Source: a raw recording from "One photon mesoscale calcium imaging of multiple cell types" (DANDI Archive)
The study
The collection holds one-photon widefield recordings of the dorsal cortex of mice expressing GCaMP6 in one class of neuron: excitatory neurons, or PV, SOM or VIP inhibitory interneurons. Excitatory-neuron mice were imaged awake and under anaesthesia, interneuron lines awake, so that cortex-wide activity can be compared across brain states and cell types.

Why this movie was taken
It is one recording of many, an awake mouse with GCaMP6 in excitatory neurons. No stimulus or behaviour is recorded, and nobody chose it for what it shows. Both hemispheres are seen from above, front at the top; the picture may be mirrored. Left: fluorescence at 470 nm excitation, vessels dark. Right: 470 nm dF/F minus 395 nm dF/F (a largely calcium-insensitive reference), each against the pixel's median in this clip, -1.5% (black) to +4.1% (white); brighter means more calcium. Signal is pooled; single cells are not resolved. Vessel-shaped changes and flicker outside the brain are residual blood or movement signals. Imaged at 10 Hz per wavelength, 3 raw frames averaged per movie frame: 200 frames, 0 to 59.7 s, an excerpt of a longer run. Smoothed; no motion or bleaching correction. Scale not reliably recorded.

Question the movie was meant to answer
How, if at all, does pooled excitatory-neuron calcium vary across the dorsal cortex and over time in this awake mouse?

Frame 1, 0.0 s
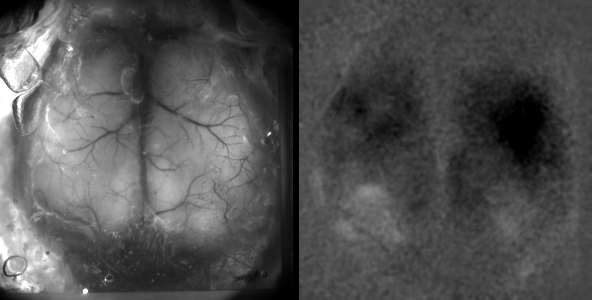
The dorsal cortex of an awake mouse lies exposed to view, its two hemispheres divided by the superior sagittal sinus, with veins and arteries branching over sensory, motor and association areas. Its excitatory neurons carry GCaMP6, which brightens when spikes and synaptic input let calcium in. Each pixel pools cell bodies, dendrites and axons of many cells; in modelled GCaMP mice, illumination peaks 300-400 µm down and layer 1 usually supplies under a tenth of the light [PMC7647397]. In other awake mice, thalamic input, long-range cortical and callosal connections, and neuromodulators tied to arousal and movement make areas rise and fall together, often as mirror-image pairs. With no stimulus recorded, this clip probes such ongoing activity.

At the start, the cortex is unevenly active. Excitatory neurons in lateral areas midway along the front-back axis, probably somatosensory cortex, sit well below their usual calcium level. The dip appears in both hemispheres but is far deeper and broader in one, so the pairing is only partial. Posterior cortex, probably visual areas, is modestly above its median on both sides, more clearly opposite the deep dip. The low patch is broad and does not follow vessels, which favours a real lull in activity, though incompletely removed blood absorption could add to it. One frame cannot say whether this lull follows an earlier burst.

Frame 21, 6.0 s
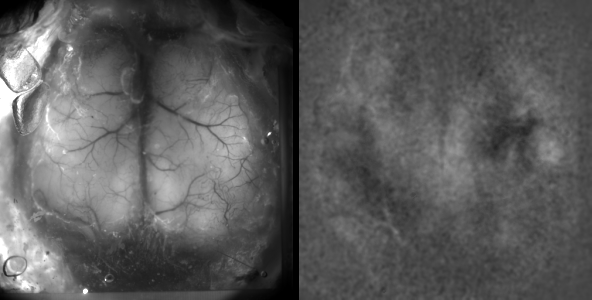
Excitatory activity shifts among cortical areas from one second to the next, rather than rising and falling as one. The somatosensory lull gives way by 1.8 s to paired lateral activity, returns in both hemispheres at 2.4-2.7 s, and lifts again by 3.6 s. From 4.8 to 5.4 s it is deep mainly in the hemisphere that held the first dip, and it has mostly refilled by 6.0 s. Uncorrected fluorescence also dips at 2.7 and 5.1 s, so such rapid reversals favour changing neural drive over slow blood-volume drift.

Two mirror-image spots beside the midline, probably retrosplenial cortex, brighten at 0.6 s, by nearly 2%, and again at 3.0 s, each time fading within about 0.6 to 0.9 s, fitting callosal coupling or shared thalamic input. At 5.1 s both anterolateral areas, perhaps motor or mouth-related sensory cortex, are active just in front of the lull. They pause at 5.4 s and peak higher at 5.7 s as the lull shrinks. Drive probably moves between networks, with local inhibition perhaps sharpening that border, but inhibitory cells are unlabelled. By 6.0 s modest activity sits medially, plus a small lateral focus in the deeper-dip hemisphere only, so pairing remains partial.

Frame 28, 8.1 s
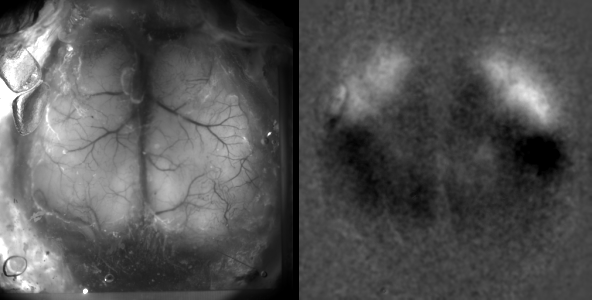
Excitatory activity swings between lateral and anterolateral cortex, with first one and then the other above its median. The small lateral focus, probably somatosensory, builds at 6.6 s while both anterolateral areas are low. It peaks at 6.9 s at about 3%, when it also extends as a band forward and medially. By 7.2 s it has weakened sharply and a matching patch is active in the opposite hemisphere, so pairing emerges with a lag. The probable retrosplenial areas dip together at 7.5 s. By 7.8 s the former focus is far below its median, and at 8.1 s both anterolateral areas are strongly active in front of lateral lulls, repeating the 5.1 s arrangement 1.2 s after the lateral peak.

This lull does follow a burst at the same site. Recruited inhibition or withdrawn drive could silence those neurons. However, uncorrected fluorescence falls even further there, to about 3% below its median at 7.8 s, so a local blood-flow increase after the burst is likely, and incompletely removed absorption could deepen the lull. The nearly simultaneous anterolateral surge suggests shared drive, perhaps linked to face or forelimb movement, though none was recorded.

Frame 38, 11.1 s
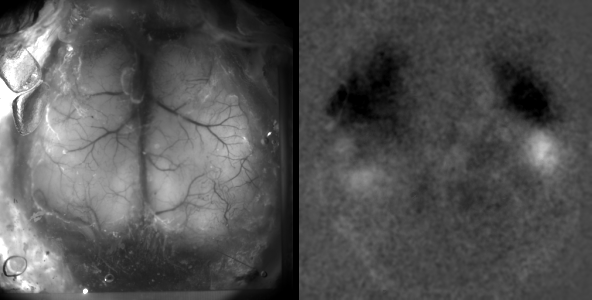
Excitatory activity again alternates between anterolateral and lateral cortex, and by 11.1 s the 8.1 s pattern has reversed: both anterolateral areas are far below their medians while the lateral, probably somatosensory, focus is active again. Both anterolateral areas return near their medians by 8.7 s as medial cortex, probably retrosplenial or medial parietal, briefly brightens across the midline. The lateral focus flickers on at 9.0 s and is already low at 9.3 s. Both anterolateral areas pulse at 9.6 s, falter at 9.9 s while probable retrosplenial cortex dips, recover a weaker activity at 10.2-10.5 s, then drop.

The 8.1 s surge left no comparable anterolateral dip at 8.7 s, so deep suppression does not follow every burst within that time. Withdrawn shared drive or recruited inhibition probably explains the fast paired fall. Uncorrected fluorescence falls there by 2 to 3%, more than the corrected signal, so increased blood absorption accompanies it and could deepen the residual dip. Anterolateral areas stay tightly paired, whereas the lateral focus has only a weaker, more posterior counterpart across the midline, suggesting more hemisphere-specific drive, perhaps sensory.

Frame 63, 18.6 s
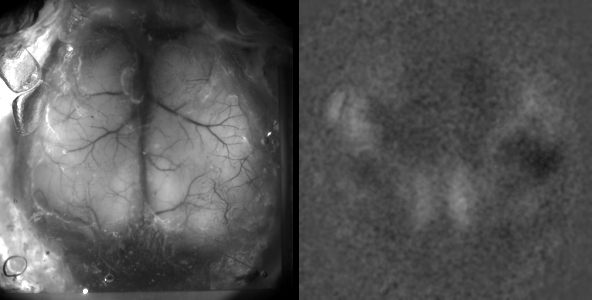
Excitatory activity trades between anterolateral, lateral and medial cortex in brief, mostly paired pulses. By 12.3 s the deep anterolateral dips have reversed into paired activity while medial cortex falls, most sharply in probable retrosplenial cortex of the deeper-dip hemisphere. Posterior areas, probably visual and retrosplenial, are modestly active at 13.5 s, then most of the cortex dips at 14.1 s and the anterolateral pair stays deeply low through 15.0 s. At 15.6-15.9 s that pair is active again and the retrosplenial pair sinks to about 1% below its median, repeating the 12.3 s opposition.

Retrosplenial cortex then fires a strong, nearly balanced pulse at 18.0 s, reaching 2 to 3%, while the anterolateral areas are only slightly low. By 18.6 s its fading activity coexists with a one-sided anterolateral patch, so the opposition is loose and probably reflects shifting shared drive rather than strict mutual inhibition. The lateral focus is active with the anterolateral areas at 12.3 s, so its earlier alternation with them is not fixed. It has a counterpart at 16.2 s, along with paired frontal spots, but is strong in one hemisphere only at 17.4 s. By 18.6 s a lull replaces it, again probably through inhibition or lost drive, with residual blood absorption possible.

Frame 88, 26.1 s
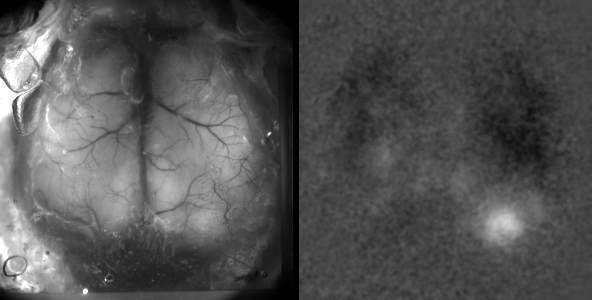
Excitatory activity withdraws from large parts of both hemispheres, then erupts in one small posterior area. After modest one-sided activity around the somatosensory lull at 19.8 s, lateral cortex falls deeply on both sides at 21.6 s and fires as paired foci 0.3 s later. Anterolateral areas fall together by 22.2 s and recover by 23.7 s, while somatosensory lulls form behind them. At 24.0 s these lulls are deep in both hemispheres and broader opposite the usual deeper-dip side, so that hemispheric bias is not fixed. Uncorrected fluorescence drops there by about 2.5%, so the lull is not created by the blood correction. By 24.9 s the suppression spans frontal and lateral cortex in both hemispheres, suggesting lost shared drive, perhaps after a change in movement or arousal.

At 26.1 s the lull is shallower but persists, mostly in the usual deeper-dip hemisphere, where a compact posterior area, probably visual cortex, is now strongly active. It was not elevated at 24.9 s, and its round shape follows no vessel, favouring a local neuronal burst. Its missing partner points to hemisphere-specific drive: in other mice, ongoing activity is less bilateral in monocular visual cortex [PMC6510533], and retinal input mostly crosses. Whether light, eye movement or spontaneous drive triggered it is unknown.

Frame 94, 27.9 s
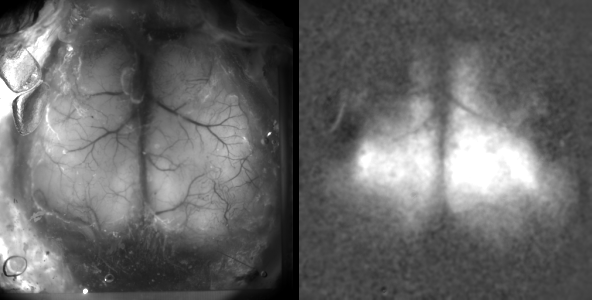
Excitatory neurons across medial and central cortex in both hemispheres now surge together, the broadest and strongest activation so far. The one-sided visual burst persists at 26.4 s but is gone by 26.7 s. Posterior cortex then falls below its median, with a paired retrosplenial dip at 27.0 s, and frontal and lateral lows last until 27.3 s. Activity builds on both sides at 27.6 s and by 27.9 s reaches the display ceiling, probably over hindlimb and trunk somatosensory and parietal cortex, with weaker extensions into medial motor and retrosplenial areas. Small anterolateral patches active at 27.6 s have faded, so the surge is selective.

Such a rapid, paired rise suggests shared thalamic and neuromodulatory drive reinforced by callosal links. Limb movement or locomotion onset could supply it, but neither was recorded. A thin arc brightens at one lateral edge, which may be a movement signal, although the surface vessels do not measurably shift. Uncorrected fluorescence itself rises by about 3%, and early blood-volume increase would usually darken it, so the surge is calcium.

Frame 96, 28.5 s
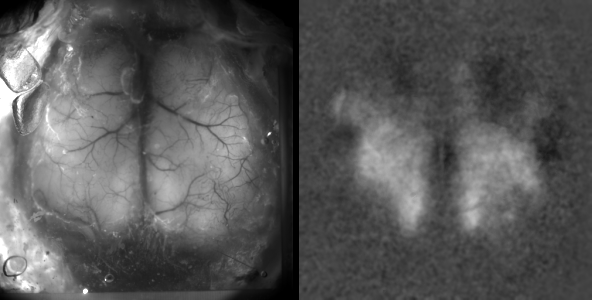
Excitatory neurons in the central, probably hindlimb/trunk somatosensory and parietal, cortex rapidly lose their calcium peak, so that the balance of activity moves backward in both hemispheres. Central cortex keeps about four fifths of its peak at 28.2 s, when the outer flanks are strongest, and about half at 28.5 s. Paired posteromedial foci, probably in retrosplenial or medial visual cortex, hold near 2% over the same time and become the most active areas. They are sustained rather than newly recruited, but this is more than a uniform decay.

Synchronous drive was probably brief: GCaMP6 lags spiking, so such a fast fall implies that firing dropped sharply. At the same time uncorrected fluorescence over central cortex falls below its median by 28.5 s, as expected when active tissue draws in more blood, so the corrected decline now depends on how well that absorption is removed. Parietal-to-retrosplenial connections or later shared input could sustain the posterior pair. Paired frontal dips appear by 28.2 s, suggesting withdrawn drive or inhibition there. A midline strip over and beside the sinus returns to slightly below its median at 28.5 s, where uncorrected fluorescence falls by more than 2%, so blood signal may contribute there.

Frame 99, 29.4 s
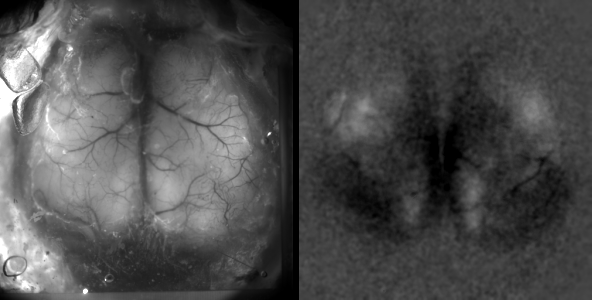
Excitatory activity leaves central cortex and splits between posteromedial and anterolateral areas, each paired across the midline. The posteromedial pair, probably retrosplenial or medial visual cortex, outlasts the central plateau and strengthens again at 29.1 s, mainly in the usual deeper-dip hemisphere, supporting continued or renewed drive. Frontal dips are deep at 28.8 s but shrink by 29.1 s, when anterolateral areas become active on both sides. They remain so at 29.4 s, while the posteromedial pair weakens. This order could reflect successive phases of movement or handover through long-range connections, but neither is recorded.

A blood-flow response now follows the surge. Uncorrected fluorescence over central cortex falls 2.5 to 3% below its median, and dark vessel outlines appear from 28.8 s, about 1.2 s after the surge began. Between 29.1 and 29.4 s, medial frontal, midline-flanking and posterolateral cortex drop well below their medians. The medial fall also appears in uncorrected fluorescence, and is deeper beside the sinus than over it, so withdrawn drive or inhibition is plausible there. Posterolateral cortex barely changes without correction, so its drop may mostly reflect recovery of the reference.

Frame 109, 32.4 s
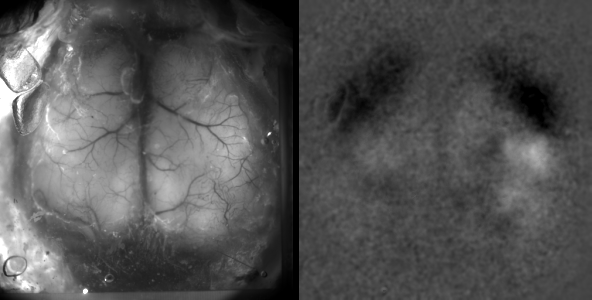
Excitatory cortex recovers from the large surge, then returns to the opposition between anterolateral and lateral areas. The anterolateral pair is still active at 29.7 s and fades by 30.3 s, as does the posteromedial pair. Posterior cortex stays low through 30.3 s, and most areas are nearer their medians by 30.9 s. Uncorrected fluorescence over central cortex recovers along the same course, from nearly 3% low at 29.4 s to near its median by 30.6 s, with a branching vessel tree dark against it. This fits a blood-flow response to the surge, so the lingering trough probably combines reduced firing with residual absorption.

At 31.2 s both anterolateral areas fire a strong pulse in front of lateral lulls. It fades at 31.5 s as one lateral focus lights up, and by 31.8 s the lateral margins are low while small paired central foci stay active. By 32.1 s both anterolateral areas are suppressed, and at 32.4 s one lateral area, probably somatosensory, is strongly active behind them, with only a weak partner opposite. This closely repeats the 11.1 s pattern. Its recurrence suggests a preferred network state: shared anterolateral drive withdraws, perhaps with recruited inhibition, while lateral input stays biased to one hemisphere.

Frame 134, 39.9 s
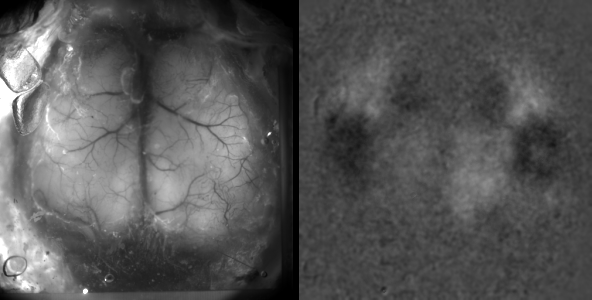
Excitatory cortex keeps returning to the arrangement with anterolateral areas active and lateral, probably somatosensory, areas suppressed behind them, as at 5.1 and 8.1 s. Lateral foci become paired at 32.7 s over a deep retrosplenial low, which reverses within 0.3 s as most of both hemispheres and a bright retrosplenial pair become active at 33.0 s. The former focus is a lull by 33.3-33.6 s; uncorrected fluorescence falls further still, so blood flow after the burst probably contributes. Paired anterolateral activity recurs at 35.1, 37.2-37.8, 39.3 and 39.9 s, most clearly over a one-sided lull at 37.5 s. At 36.0 s anterolateral and lateral areas are low together, and at 36.9 s lateral foci are active on both sides, so these neighbours are not a strict see-saw. At 37.2 s the visual site that burst at 26.1 s is briefly active again on the same side.

By 39.9 s the lateral lulls are nearly equal, medial frontal areas dip as a pair, and parietal to medial visual cortex is active mainly in the usual deeper-dip hemisphere. Shared drive probably sets the paired pattern, while local inputs add the asymmetry. That hemisphere's lull has a less suppressed centre at 39.6 and 39.9 s, with and without blood correction, hinting at surround inhibition around residual input.

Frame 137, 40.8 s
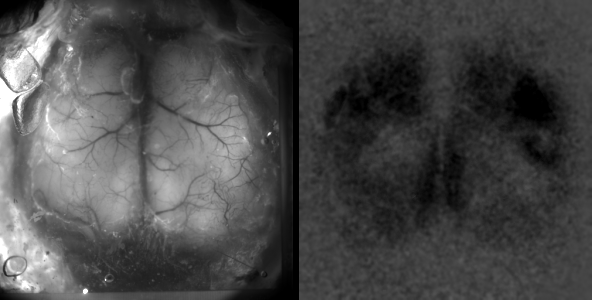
Excitatory activity withdraws from frontal and lateral cortex in both hemispheres within about half a second, ending the anterolateral-active arrangement. By 40.2 s the anterolateral areas have lost their activity and the somatosensory lull has deepened in the usual deeper-dip hemisphere, while the opposite lull has briefly eased. Small paired central foci, probably limb somatosensory cortex, stay modestly active beside a retrosplenial dip. By 40.5 s suppression forms mirror-image bands from medial frontal to lateral cortex, each with a small, less suppressed spot.

This resembles the 24.9 s withdrawal and again suggests lost shared thalamic or neuromodulatory drive, perhaps with recruited inhibition. No large surge precedes it here, and at 40.2 s uncorrected fluorescence in the deeper lull falls by about as much as the corrected signal, so blood absorption explains little of it. By 40.8 s the lateral lull is partly refilling while the anterolateral area ahead stays deeply low, and paired retrosplenial strips drop. Those strips flank the sinus rather than overlie it, favouring reduced activity in the tissue.

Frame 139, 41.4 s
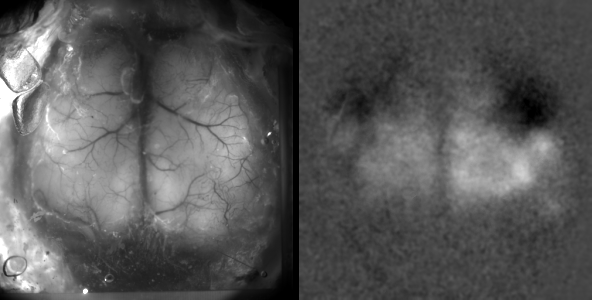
Excitatory neurons in central and parietal cortex surge in both hemispheres within about 0.6 s, reversing the withdrawal there and resembling the onset of the 27.9 s event. At this moment the surge is weaker than that peak and stronger in the usual deeper-dip hemisphere. By 41.1 s small paired foci appear, probably at the border of somatosensory and posterior parietal cortex, and the retrosplenial strips have recovered. By 41.4 s activity fills central to medial parietal cortex on both sides, brightest at the stronger early focus, while a neighbouring lateral somatosensory patch joins it. This order suggests local recruitment from the early foci, or shared thalamic and neuromodulatory drive reaching areas at slightly different times.

Frontal suppression eases by 41.1 s, but the anterolateral area deepens again in the more active hemisphere, perhaps through recruited inhibition or lost drive. Faint vessel-shaped streaks at the opposite lateral margin hint at brief movement. A shallower widespread low also lasted until 0.3 s before the 27.9 s surge began, so both surges rise out of a withdrawal, though two cases make any link tentative.

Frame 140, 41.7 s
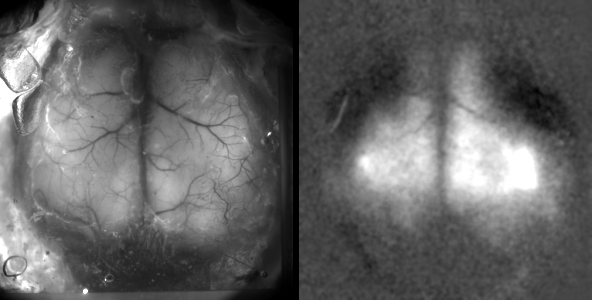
Excitatory neurons in central and parietal cortex drive the surge to its peak in both hemispheres within a single 0.3 s step. It covers nearly as much cortex as the 27.9 s event, but central cortex reaches only about 3.3% above its median, against roughly 4% or more then. The lateral focus in the more active hemisphere, probably at the somatosensory-parietal border, reaches the display ceiling, and a smaller mirror-image focus lights up opposite, supporting callosal coupling or shared thalamic input with a lasting hemispheric bias. Activity also extends forward along the midline, probably into medial motor cortex, and weakly backward.

The neighbouring somatosensory patch active at 41.4 s is already weakening. The deepest anterolateral suppression eases, but low activity still borders the surge on both sides, so recruitment stays selective, perhaps through lateral inhibition or withdrawn drive. A sharper arc at the opposite lateral margin, as at 27.9 s, may be a movement signal, although the surface vessels do not measurably shift; locomotion or limb movement would fit but was not recorded. The sinus and veins stay dark because they contain no labelled neurons.

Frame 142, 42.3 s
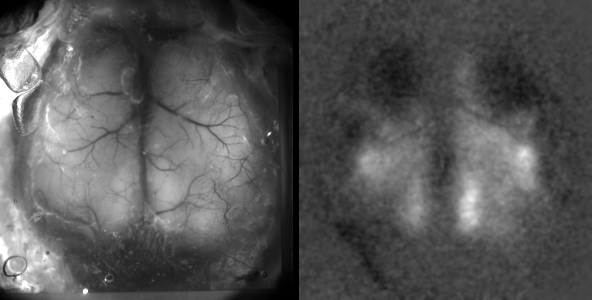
Excitatory neurons in central and parietal cortex lose their surge almost as fast as they gained it, and activity moves back to a posteromedial pair, probably retrosplenial or medial visual cortex. By 42.0 s the central plateau has fallen sharply on both sides while the lateral foci, probably at the somatosensory-parietal border, outlast it. By 42.3 s those foci have weakened too, and the posteromedial pair, not distinct 0.3 s earlier, stands out, stronger in the more active hemisphere. Its rise during the central decline shows new recruitment rather than slower decay.

The same order, at a similar 0.6 s lag from the peak, followed the 27.9 s surge. The repeat strengthens the case for a preferred sequence, through parietal-to-retrosplenial connections or successive phases of a movement. The lateral margin arc fades, hinting that any movement is easing. Frontal lows become compact and well paired, probably from withdrawn drive or inhibition. The midline darkening overlaps the sinus, so residual blood signal may contribute there.

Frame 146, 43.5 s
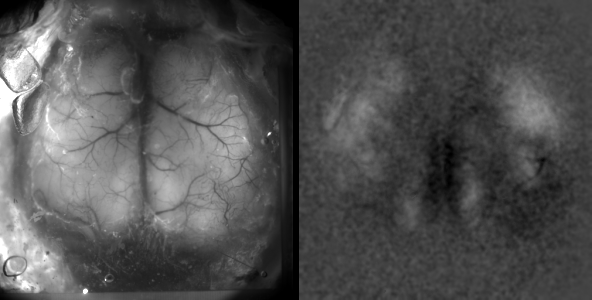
Excitatory activity lingers in central and parietal cortex and strengthens posteromedially before it passes to the anterolateral areas. At 42.6 s the corrected central signal rises again to about 2% on both sides. Uncorrected fluorescence there does not rise while the blood-sensitive reference keeps falling, so this may be renewed firing masked by growing absorption, or imperfect correction. The posteromedial pair, probably retrosplenial or medial visual cortex, becomes nearly balanced as its weaker member rises, with and without correction. That pair extends forward at 42.9 s as central cortex fades. By 43.2 s drive has collapsed across most areas, leaving mainly one retrosplenial focus in the more active hemisphere.

At 43.5 s both anterolateral areas are active, more strongly in that same hemisphere, while midline-flanking cortex is deeply low. The central, posteromedial, anterolateral order thus repeats the 27.9 s sequence, but the last step comes 1.8 s after the peak instead of 1.2 s. As after the first surge, uncorrected fluorescence over central cortex dips by about 2% near 43 s along a dark branching vessel tree, a probable blood-flow response. Withdrawn drive or inhibition could produce the medial low, but residual blood signal probably contributes to it and to the dark vessel-like marks laterally.

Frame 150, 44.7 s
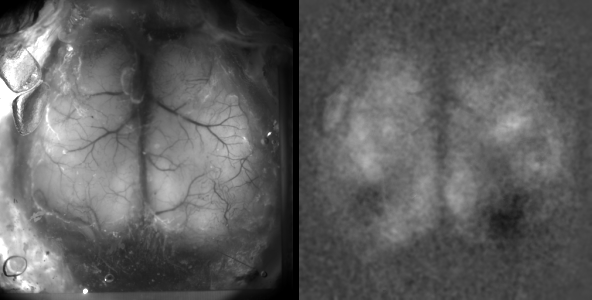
Excitatory activity spreads from separate foci to a broad, moderate rise across both hemispheres, while probable visual cortex stays low after correction. As anterolateral activity fades at 43.8 s, a retrosplenial or medial parietal pair brightens, more strongly in the usual deeper-dip hemisphere, and the midline-flanking low largely disappears. That step is mostly in the uncorrected fluorescence, so slow blood volume is not its only cause. Posterior suppression spans both hemispheres at 44.1 s, then the retrosplenial pair rebounds at 44.4 s with small paired frontal spots. By 44.7 s frontal, somatosensory and posteromedial areas are active together, while the sinus does not brighten, fitting a tissue signal.

Shared thalamic or neuromodulatory drive probably recruits these areas, so they need not compete as in earlier alternations. The visual lows last from 43.8 s, deeper in the usual deeper-dip hemisphere. Uncorrected fluorescence there is not low but about 1% above its median by 44.1-44.4 s; the low appears because the blood-sensitive reference rises more, by up to 2%. Reduced absorption after the hyperaemia could cause that rise, so weak visual input or local inhibition is possible but not shown.

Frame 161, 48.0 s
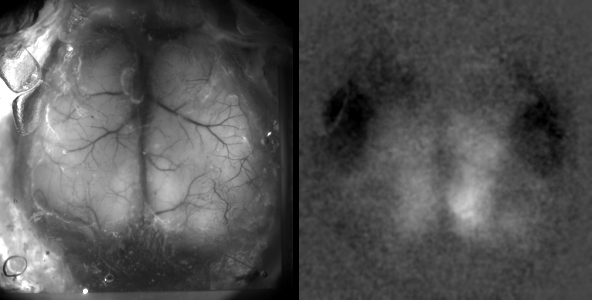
Excitatory activity moves into the paired anterolateral areas and then reverses into medial cortex. The broad rise has collapsed by 45.3 s, leaving scattered foci; the most persistent, probably limb somatosensory cortex in the usual deeper-dip hemisphere, lasts through 45.9 s. The anterolateral pair strengthens sharply by 46.2 s, with compact lateral lulls behind it at 46.8 s, as at 8.1 s. Probable visual cortex rises in that same 0.3 s step, ending the corrected lows. The blood-sensitive reference stays about 2.5% high there, so those lows were probably at least partly set by absorption, and a real rise in calcium ends them.

Activity is broad rather than opposed at 47.1 s, when anterolateral, central and visual areas are all above their medians. One visual focus, at the site of the 26.1 s burst, is strongest at 47.7 s. At 47.4 s fading anterolateral activity coincides with a retrosplenial low spreading into tissue beside the sinus. By 48.0 s both anterolateral and lateral areas are deeply suppressed while medial parietal and retrosplenial cortex is active, more strongly in the usual deeper-dip hemisphere. Sensorimotor and medial networks can therefore oppose or join each other, perhaps as movement or arousal drive changes. The lateral-margin arc reappears, so brief movement may contribute there.

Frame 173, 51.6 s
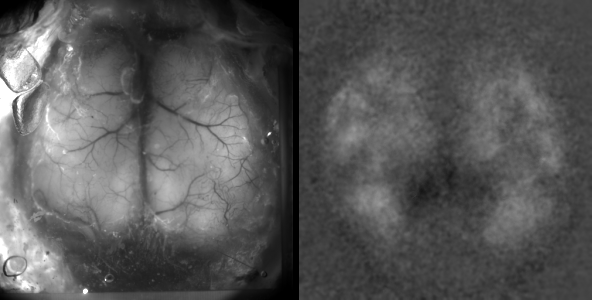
Excitatory activity passes from medial cortex to a ring of frontal, lateral and posterior areas, reversing the 48.0 s pattern. Suppression spreads forward from anterolateral and lateral cortex and is deep and paired frontally by 48.9 s, where it mostly persists until 50.1 s. Behind it, central cortex is moderately active at 48.6 s, then fades. Probable retrosplenial cortex in the usual deeper-dip hemisphere pulses about every 0.6 s, at 48.0, 48.6, 49.2, 49.8 and 50.4 s, falling back between pulses, with a weaker partner. The pulses also appear in uncorrected fluorescence and are absent outside the brain, so rhythmic drive is plausible, though sampling every 0.3 s could disguise a faster rhythm.

Small paired frontal spots replace the frontal suppression at 50.4 s. By 51.0 s the retrosplenial focus is weak and lateral areas are active on both sides. At 51.6 s frontal, lateral and probable visual areas are active together around a retrosplenial and medial parietal low. Visual cortex, low during the 44.7 s rise, now joins as a pair, so its recruitment is flexible. Shared arousal or thalamic drive probably links the ring, while withdrawn drive or inhibition quiets the medial network. The low extends into tissue beside the sinus, favouring reduced firing, though residual blood signal may contribute.

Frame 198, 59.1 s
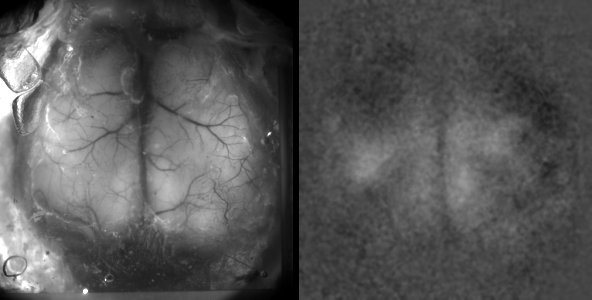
Excitatory activity returns to medial cortex, then alternates again between anterolateral and lateral areas. By 52.8 s the 51.6 s medial low has reversed into paired central and retrosplenial activity beside a deep lateral lull in the usual deeper-dip hemisphere. Just behind that lull, a strong lateral focus appears at 54.0 s, becomes a deep lull at 54.6 s and is deeply low again at 55.2 s while a retrosplenial pair is modestly active. Withdrawn sensory drive or recruited inhibition could alternate this patch; uncorrected fluorescence falls even further at 54.6 s, so blood absorption after the burst probably contributes.

Anterolateral areas are deeply low on both sides at 56.1-56.7 s, with paired lateral activity behind them, and surge to about 2% on both sides at 57.3 s. They weaken at 57.6 s, return at 57.9 s, and are low again by 58.5 s. At 59.1 s moderate activity fills central and medial parietal cortex and the sinus stays dark, fitting a tissue signal. The strongest lateral focus now lies opposite the 54.0 s one, so the hemispheric bias is flexible. Shared drive, perhaps from movement or arousal, probably keeps switching these networks, without an external cue being needed or excluded.

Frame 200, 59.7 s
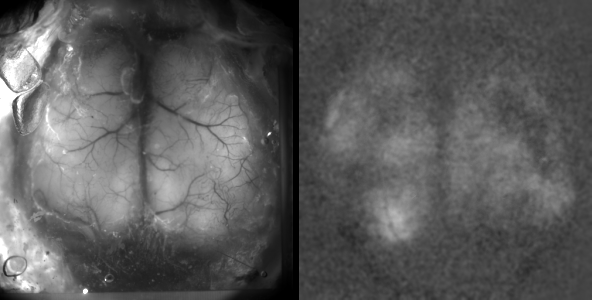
Excitatory neurons in one posterior area, probably visual cortex, burst within a single 0.3 s step, after activity had withdrawn from posterior cortex on both sides. By 59.4 s the lateral focus seen at 59.1 s has collapsed and the anterolateral lows have lifted, while probable visual and retrosplenial areas dip as a pair. By 59.7 s a strong posterior focus fills part of that dip in the hemisphere that held the lateral focus. Thin vessels stay dark across it, fitting calcium in the surrounding tissue.

This resembles the 26.1 s burst but lies in the opposite hemisphere and about a third nearer the midline, so it may be a different, more medial visual area rather than its mirror site. Either side can clearly be recruited without a matching partner, perhaps by eye-specific input or spontaneous drive. The weaker patch across the midline is far more lateral, so it is not a mirror partner. Modest anterolateral and central activity accompanies the burst, suggesting some shared drive. Over this minute, the cortex moves among recurring, loosely paired patterns, with local bursts adding asymmetry; the clip ends before this burst resolves.

